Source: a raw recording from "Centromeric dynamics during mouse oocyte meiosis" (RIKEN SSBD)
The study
Confocal time-lapses of mouse oocytes in meiosis, on SUMO, PIAS ligases (SUMO E3 ligases), Sgo2 and PP2A at centromeres, and on centromeric cohesion. Rec8 is the meiotic cohesin subunit that separase cuts; CENP-C is a kinetochore protein.

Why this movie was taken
It is one of several recordings of oocytes expressing mNeonGreen-PIAS(dn)-Rec8f-CENP-C, a dominant-negative PIAS tethered to kinetochores through what is, by its name, a cleavable Rec8 fragment. The companion set uses a non-cleavable version (nc), so the two can be compared. That the design makes the tether removable by separase is inferred from the names. Left panel: fluorescence, maximum projection of 10 planes 2.6 µm apart; green is the mNeonGreen fusion, magenta is H2B-mCherry (chromosomes). Right panel: transmitted light, middle plane only. 161 frames, about 5.86 min apart, 0 to 937.1 min; field 30 µm, 0.119 µm per pixel. The stage at the first frame is not recorded. Two frames are missing (black). Whole-field jumps are probably re-centring. Contrast is fixed per channel for this movie, so weak green may be mostly background; bleaching is uncorrected, and depth is lost in the projection.

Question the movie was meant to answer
Where is the tethered fusion over time, and how do the chromosomes behave through meiosis in its presence?

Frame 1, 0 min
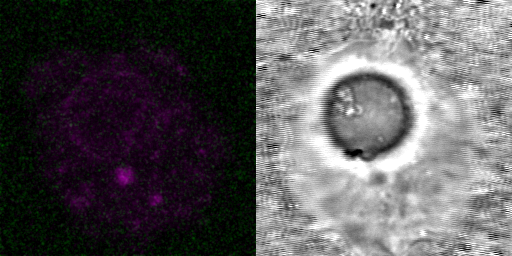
This oocyte is still in prophase I, with its nucleus (the germinal vesicle) intact. In transmitted light a smooth, roughly 10 µm nucleolus sits inside a paler nucleoplasm about 25 µm across, with granular cytoplasm beyond. Faint H2B-mCherry fills the nucleus, traces a weak rim around the nucleolus and is brighter in a few clumps, probably chromocentres where pericentromeric heterochromatin gathers. Chromosomes have not condensed into separate bivalents.

When a mouse oocyte resumes meiosis, Cdk1 activity rises, the nuclear envelope breaks down, and bivalents condense and attach to a spindle. In normal meiosis, separase then cuts Rec8 along chromosome arms at anaphase I, while Sgo2-PP2A protects centromeric Rec8 so that sister chromatids stay paired until meiosis II. SUMO ligases of the PIAS family may regulate these centromere proteins. The fusion is meant to place dominant-negative PIAS at kinetochores through CENP-C, and its Rec8 fragment, judging by the name, should let separase release it.

No mNeonGreen foci rise above the noise, so the fusion is not yet detectable at centromeres. A very weak signal is about twice as strong in the cytoplasm as over the nucleus. The fusion may therefore already be present but kept out of the nucleus, although autofluorescent cytoplasm would look the same. If it was introduced as mRNA, which is likely, translation may also have only begun. The weak H2B-mCherry fits early expression too, although a low fixed display contrast could contribute.

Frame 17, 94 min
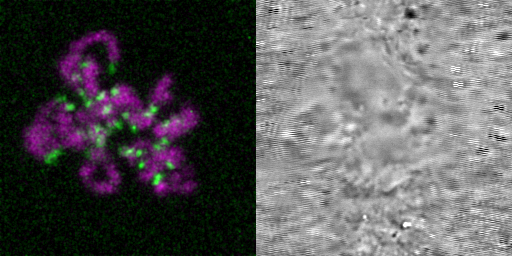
The oocyte has resumed meiosis and entered prometaphase I. At 64 min the nucleolus and nuclear boundary are still intact, but H2B-mCherry is already gathering into thicker masses, so condensation starts before germinal vesicle breakdown. At 70 min a nucleolus still sits among thread-like chromatin. By 76 min it has dispersed, leaving only remnants, the nuclear boundary is gone, and the chromatin has drawn into compact clumps, as expected when Cdk1 activity rises. By 94 min individual bivalents are emerging, including loop-shaped ones whose arms are probably held by chiasmata and arm cohesin.

mNeonGreen foci, undetectable at 76 min, appear on the chromosomes at 82 min and brighten to mark several dozen sites by 94 min, consistent with kinetochores. Loading begins within minutes of breakdown. Before it, the weak signal was lower over the nucleus than in the cytoplasm, so the fusion may have been kept out of the nucleus; stronger CENP-C binding at M-phase entry is also possible. A slow build-up of translation alone would not readily explain so sharp a start. Many foci lie toward the centre with arms projecting outward, which may reflect capture by an early, unlabelled spindle. Separase release is not yet being tested.

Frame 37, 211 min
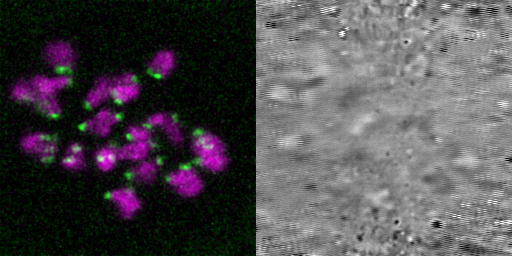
The oocyte remains in prometaphase I, with its chromosomes now individualised and captured but not aligned. The loops and long arms, still visible at 111 min, have shortened into compact bodies by 135 min, probably through condensin-driven compaction. Clear gaps then separate most bivalents, which spread over about 25 µm, probably as spindle microtubules and motors push arms outward.

mNeonGreen stays in discrete foci at chromosome ends, so the tether still holds the fusion at kinetochores. Many peripheral bivalents keep these foci facing inward and their arms outward, resembling the prometaphase belt described in normal mouse oocytes. A few, between 152 and 211 min, carry foci at opposite ends, and some look stretched, suggesting that homologues are being pulled toward opposite poles. Their axes do not share one direction, and neighbours keep rearranging, so stable bi-orientation is not established across the set.

Lack of a plate some 135 min after breakdown is not in itself a defect, as this stage normally lasts hours. No homologue separation or general loss of foci suggests separase activity yet.

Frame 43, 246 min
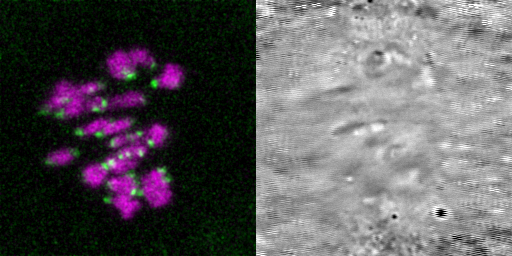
The oocyte is moving from scattered prometaphase I bivalents toward a bipolar array, though it has no metaphase plate yet. From about 228 min, several bivalents lengthen into near-parallel rods, some with mNeonGreen foci at both ends. This suggests that homologous kinetochores are being pulled toward opposite poles while chiasmata and arm cohesin resist. Faint aligned streaks in transmitted light run the same way, consistent with a spindle along that axis.

The chromosome set has also narrowed along this direction, from about 25 to 17 µm, while staying about 20 µm across it, as expected if bivalents are congressing toward an equator. Rotation of the spindle in the projection could contribute. Alignment is incomplete: rounded bivalents remain at the edges, some with foci facing inward, and neighbours still rearrange between frames. The row of foci crossing the lower bivalents probably comes from overlapping chromosomes.

The fusion remains at kinetochores and homologues stay joined, so there is no sign of separase activity. Kinetochore-tethered dominant-negative PIAS has not prevented this co-orientation.

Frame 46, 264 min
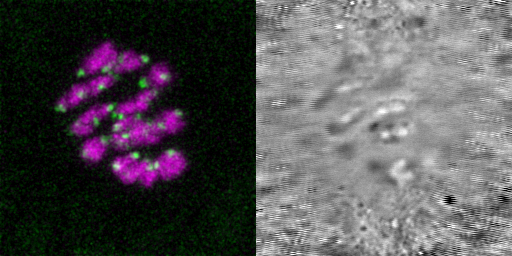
The oocyte is still in late prometaphase I, with its bivalents drawing closer together and staying co-oriented along a shared axis, but without a tight plate. The set shortens mainly along the spindle, from about 17 to 14 µm between 246 and 264 min, and only from about 20 to 18.5 µm across it. A bivalent lying apart on one side moves inward until it sits beside its neighbours. Both changes are what congression toward the equator by chromosome-bound motors and kinetochore microtubules would produce.

The parallel rods have swung round by roughly 15°, and the transmitted-light streaks appear to follow, which suggests that the whole spindle is rotating and carrying its chromosomes. Rotation in depth could account for part of the narrowing. Bivalents remain staggered along the axis, and rounded ones at the edge may be seen end-on or still lack bipolar attachment.

The rods on either side of the middle are not separating homologues, because the set is tightening rather than splitting. mNeonGreen foci persist, many at rod ends, so neither tether release nor arm-cohesin cleavage is evident.

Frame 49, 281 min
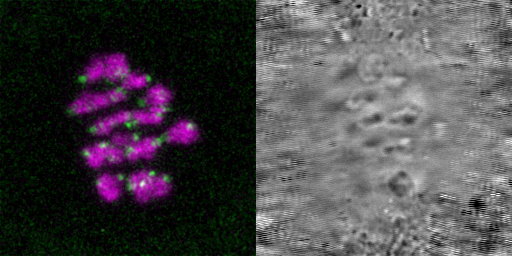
The oocyte is still in late prometaphase I, with its spindle swinging back and its bivalents settling into a looser form of a plate. The parallel rods return through about 10-15°, reversing the turn seen up to 264 min, and the streaks in transmitted light follow. The top and bottom groups shift in opposite directions, so the array is probably rotating with the spindle as one body. This back-and-forth suggests that the spindle is not yet anchored in one orientation. Most bivalents now stack across the spindle axis, within about 14 µm along it and 18 µm across, little changed since 264 min.

Congression is not one-way. Between 275 and 281 min, one rounded bivalent moves about 1.5 µm out from its neighbours, with a focus at its outer edge and fainter mNeonGreen facing inward. It is probably being pulled toward one pole by unbalanced or still-correcting attachments, though projection could exaggerate the gap. Since only this bivalent moves out and the rest stay together, this is not anaphase. The fusion remains in kinetochore foci, so there is still no sign of tether cleavage.

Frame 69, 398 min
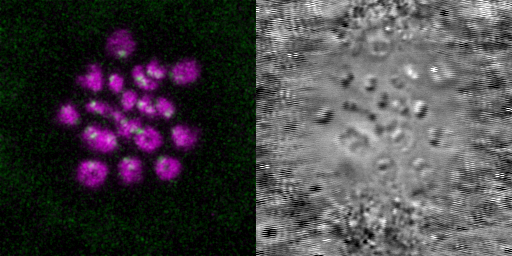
The bipolar bivalent array has probably turned in depth, so the oocyte's spindle is now seen nearly from a pole. The rods still stack side by side up to 322 min, then foreshorten between 340 and 381 min into separate rounded bodies, while the transmitted-light streaks give way to a clearer round zone. About 20 bodies remain, the number of mouse bivalents, arguing against wholesale homologue separation. Smaller ones lie centrally and larger ones peripherally, as in many metaphase plates viewed from the pole.

The oocyte may therefore be at or near metaphase I, some 5 h after breakdown, but this view cannot show alignment along the spindle axis. Real scattering or spindle disorganisation remains possible. The bivalent that had moved out rejoined its neighbours by 299 min.

mNeonGreen foci increasingly overlie the bodies, as end-on kinetochores would. They also look dimmer; bleaching or depth could explain this, so partial release remains unproven.

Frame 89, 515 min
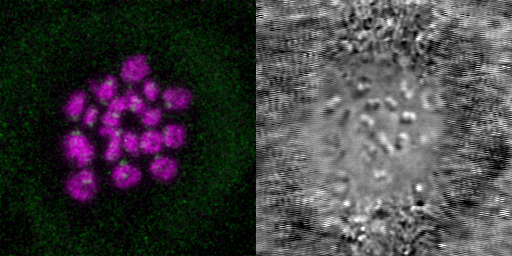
The oocyte is still holding in late prometaphase or metaphase I, with intact bivalents on a spindle probably still seen from near a pole. The roughly 20 rounded bodies keep much of their arrangement for almost 2 h, small ones inside and large ones outside. They turn together by about 15° by 410-422 min and drift back from about 445 to 490 min, then a little further by 515 min. This shared turning suggests that one spindle holds them, which weakens the alternative of scattered, disorganised chromosomes. The set tightens only slightly, while the inner bivalents shuffle and by 515 min surround a small gap. A central spindle bundle could occupy that gap, but one frame cannot establish a stable ring.

mNeonGreen foci persist but fade to a little under half of their early prometaphase brightness, while a faint diffuse signal rises in the cytoplasm around the spindle. An oocyte from the companion set with the non-cleavable fusion shows much the same fading and cytoplasmic rise before its homologues separate, so separase is not needed for either. Partial exchange from kinetochores could explain both, as could new synthesis or autofluorescence outside plus bleaching at the foci.

In other mouse oocytes anaphase I comes around 8 h after breakdown (PMC12436617), so at about 7.3 h its absence is not yet clearly a delay.

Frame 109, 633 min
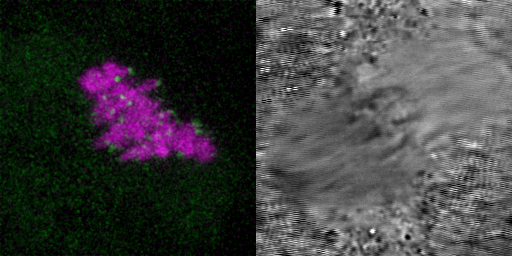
The oocyte has reached metaphase I or is very close to it, with its bivalents on a compact plate across a bipolar spindle. Between 533 and 574 min the rounded bodies lengthen into parallel rods and spindle streaks reappear alongside them, so the spindle has probably turned from a near-polar to a side view. This supports the earlier polar-view reading over scattered chromosomes.

The set then tightens until the bulk of the chromatin spans roughly 9 µm along the spindle and 17 µm across. One bivalent standing apart at the plate's end at 574 min is back beside its neighbours by 592 min, which suggests real late congression as well as the changing view.

By 615-633 min, mNeonGreen foci lie on both faces of the plate, many at rod tips, as expected when homologous kinetochores are pulled poleward against arm cohesin. They stand out more clearly against the plate's edge, but their brightness stays at a little under half of the early prometaphase level, so the earlier fading was mostly not due to viewing angle. About 9.3 h after breakdown, homologues remain joined and the fusion stays tethered, so there is no sign of separase activity.

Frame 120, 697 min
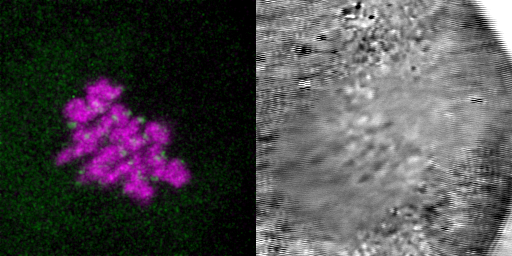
The oocyte has still not entered anaphase I, with bivalents joined on a bipolar spindle, but its compact plate has opened into a looser, probably oblique array. The plate turns by 656-668 min while bivalents at its ends stand apart as rounded bodies. By 697 min the bulk of the set is about 11 µm thick and 15 µm long, against about 9 and 17 µm before. Long transmitted-light streaks shorten and the clear zone looks rounder from 685 min, so the spindle has probably tilted in depth again. Genuine loosening of alignment could contribute, so the earlier compact plate may not be a settled metaphase.

mNeonGreen foci lie on both faces at 656-668 min and then increasingly overlie the chromosomes, which also fits tilting. No two homologue sets form, and the foci persist, so neither cohesin cleavage nor tether release is evident about 10.4 h after breakdown. Since other mouse oocytes reach anaphase I around 8 h (PMC12436617), division is now running late.

The cell edge now lies near the spindle; slight migration toward the cortex is possible, but re-centring obscures how much.

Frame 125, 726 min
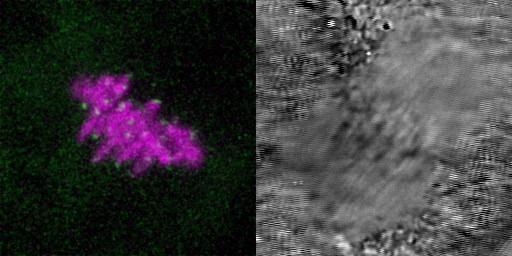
The oocyte re-forms a metaphase I-like plate across a bipolar spindle, without entering anaphase. From 703 to 726 min the bulk of the loose array narrows from about 11 to 9 µm while keeping a length of 16-17 µm, and long streaks reappear on both sides in transmitted light by 720 min. Return of the spindle to a side view probably explains much of this, which supports tilting over true disorganisation at 697 min. Some late congression is also possible, since rounded bivalents standing apart at the edge draw in by 709-715 min.

The plate stays ragged at 726 min, with rod tips projecting from its faces and one end group partly offset, so alignment is not tight. mNeonGreen foci remain on both faces, as kinetochores under opposing pull would. Joined homologues argue against separase activation about 10.8 h after breakdown. The foci add less to that argument, because in other oocytes with the same fusion they were still visible just after homologues separated. The cell edge is now farther from the plate, so the suggested cortical migration is not supported.

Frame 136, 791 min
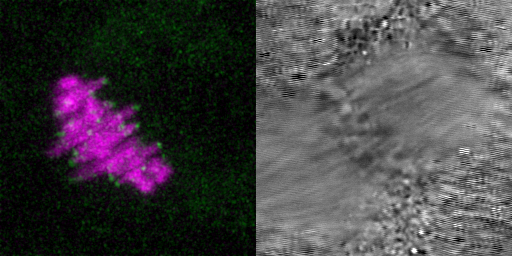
The oocyte holds a metaphase I-like plate without anaphase, and its bivalents remain under bipolar tension. From about 750 min, many rod tips carry mNeonGreen foci, clearest along one face, with fainter ones opposite. This fits end-on kinetochore pulling while arm cohesin keeps homologues joined. The plate and transmitted-light streaks turn together by roughly 15-20°, so the spindle is probably rotating as one body.

The offset end group at 738-750 min comes back into line by about 767 min, but rods still jut from both faces. Uneven pulling or late attachment correction may explain this raggedness; overlap in the projection could exaggerate it.

Some 11.9 h after breakdown, anaphase I is late: other mouse oocytes reach it around 8 h (PMC12436617), and two companion oocytes with the same cleavable fusion separated homologues about 6-6.5 h after their foci appeared. The delay therefore does not follow from the fusion alone. Persistent spindle checkpoint signalling or imaging stress could hold this oocyte, and a higher dose of the fusion here cannot be excluded. Retained foci give no sign of tether cleavage.

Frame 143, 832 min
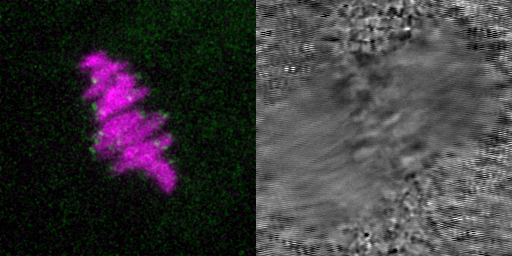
The oocyte is still holding joined bivalents on a bipolar spindle, with no anaphase I by about 12.6 h after breakdown, which makes the delay clearer without showing its cause. The plate keeps roughly its length and width but its long axis turns by about 15°, while the transmitted-light streaks do not clearly follow. Part of this turn therefore probably comes from bivalents shifting along the spindle at the plate's ends rather than from the spindle rotating as one body.

Individual bivalents remain unsettled. From 814 min a long rod juts from one face, reaching about 3 µm at 820 min and drawing back by 826-832 min. A mNeonGreen focus sits at its tip, clear at 814 and 826 min and faint at 820 min, with others along its length. The excursion therefore looks kinetochore-led, as if one pole were briefly pulling harder, although overlapping neighbours could mislead. The cleft at 832 min runs along the spindle axis, so it parts neighbouring bivalents rather than homologues.

mNeonGreen foci still mark both faces, and apart from brief dimming at 802 min, which may reflect focus, their brightness stays near that of the previous hours. Tether release is not evident.

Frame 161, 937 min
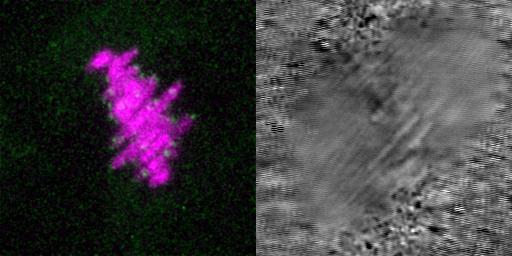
The oocyte ends the recording still before anaphase I, about 14.4 h after breakdown, with joined bivalents on a bipolar spindle. Other mouse oocytes reach anaphase I around 8 h (PMC12436617), so a marked delay or arrest is now likely. Four companion oocytes, two with this fusion and two with its non-cleavable form, separated homologues about 6-7.5 h after their kinetochore foci appeared. The fusion alone therefore does not explain the failure here. Checkpoint signalling from unstable attachments, imaging stress, a higher dose of the fusion or poor oocyte quality could each do so, and this movie cannot separate them.

Bivalents keep making excursions to both sides. Rods jut from one face at 849 min and from the other at 920-937 min, several with mNeonGreen at their tips. These look kinetochore-led and probably reflect uneven poleward pulling. Rods and transmitted-light streaks turn by about 15° while the plate's long axis does not follow, so bivalents end more staggered along the spindle, although depth tilt could contribute.

mNeonGreen foci persist on both faces, with no further fading. Separase-dependent tether release was never visibly tested: bipolar attachment formed with the fusion in place, but homologue separation did not follow.

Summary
In meiosis I, spindle fibres pull homologous kinetochores toward opposite poles while chiasmata and arm cohesin hold each bivalent together. Anaphase normally follows when the checkpoint is satisfied and separase cuts Rec8. This oocyte began in prophase I with an intact nucleus and broke down its nuclear envelope between 64 and 76 min. mNeonGreen foci appeared at 82 min on the condensing bivalents, which became compact by 135 min. From about 228 min many bivalents aligned in parallel, suggesting bipolar pulling. The array turned one way until 264 min, swung back, then probably tilted toward a polar view (about 340-515 min), showing roughly 20 separate bodies, and returned to a side view by 574 min. A compact metaphase I-like plate formed by 615-633 min, seemed to loosen at 697 min, probably mainly by tilting, and re-formed by 720-726 min. It stayed ragged, with rods still jutting from its faces at 937 min. Anaphase I never came in about 14.4 h after breakdown, against around 8 h in other mouse oocytes (PMC12436617), so a marked delay or arrest is likely.

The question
The movie answers partly. The fusion is undetectable at kinetochores until 76 min, appears there at 82 min, and persists to 937 min, often on both plate faces or at rod tips (246, 633, 937 min). The foci fade to a little under half their early brightness by about 515 min while cytoplasmic signal rises, then hold steady to the end. A non-cleavable companion shows similar fading and rise before anaphase, so this need not involve separase. Chromosomes condense, co-orient and form a plate in the fusion's presence, but alignment stays imperfect (726, 937 min) and homologues do not visibly separate, so separase-dependent release is not tested here. The delay is not a regular effect of the fusion: two other oocytes with it, and two with the non-cleavable form, separated homologues about 6-7.5 h after foci appeared. In the two cleavable ones, foci were still visible just after separation, so retained foci alone do not exclude separase activity. Whether dominant-negative PIAS contributes still needs oocytes without it.

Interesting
1. Bivalents sort by size in the probable polar view, small inside and large outside (398-515 min). Larger chromosomes may be pushed outward by polar forces or excluded from a central microtubule bundle. I am fairly sure of the pattern, not its cause. Three-dimensional tracking with labelled tubulin, and inhibition of chromokinesins, would test it.

2. Individual bivalents still leave the plate hours after it forms, led by kinetochore foci at their tips (814-826, 849, 920-937 min). Unstable attachments could keep the checkpoint active and delay anaphase in this oocyte while its companions divide; I hold this moderately, because projection may exaggerate the excursions. Faster imaging, Mad2 staining, cold-stable fibre assays and Mps1 inhibition would test it; if inhibition triggers anaphase, it would also test tether release.

3. The fusion loads abruptly between 76 and 82 min, within minutes of envelope breakdown, and brightens over the next half hour. Before breakdown the weak signal is about twice as strong in the cytoplasm as over the nucleus, which fits nuclear exclusion, though autofluorescence could look the same. M-phase-dependent CENP-C binding is the alternative. The timing is clear, the mechanism uncertain. Adding a nuclear localisation signal, or holding expressing oocytes in prophase before release, would separate these from simple expression timing.

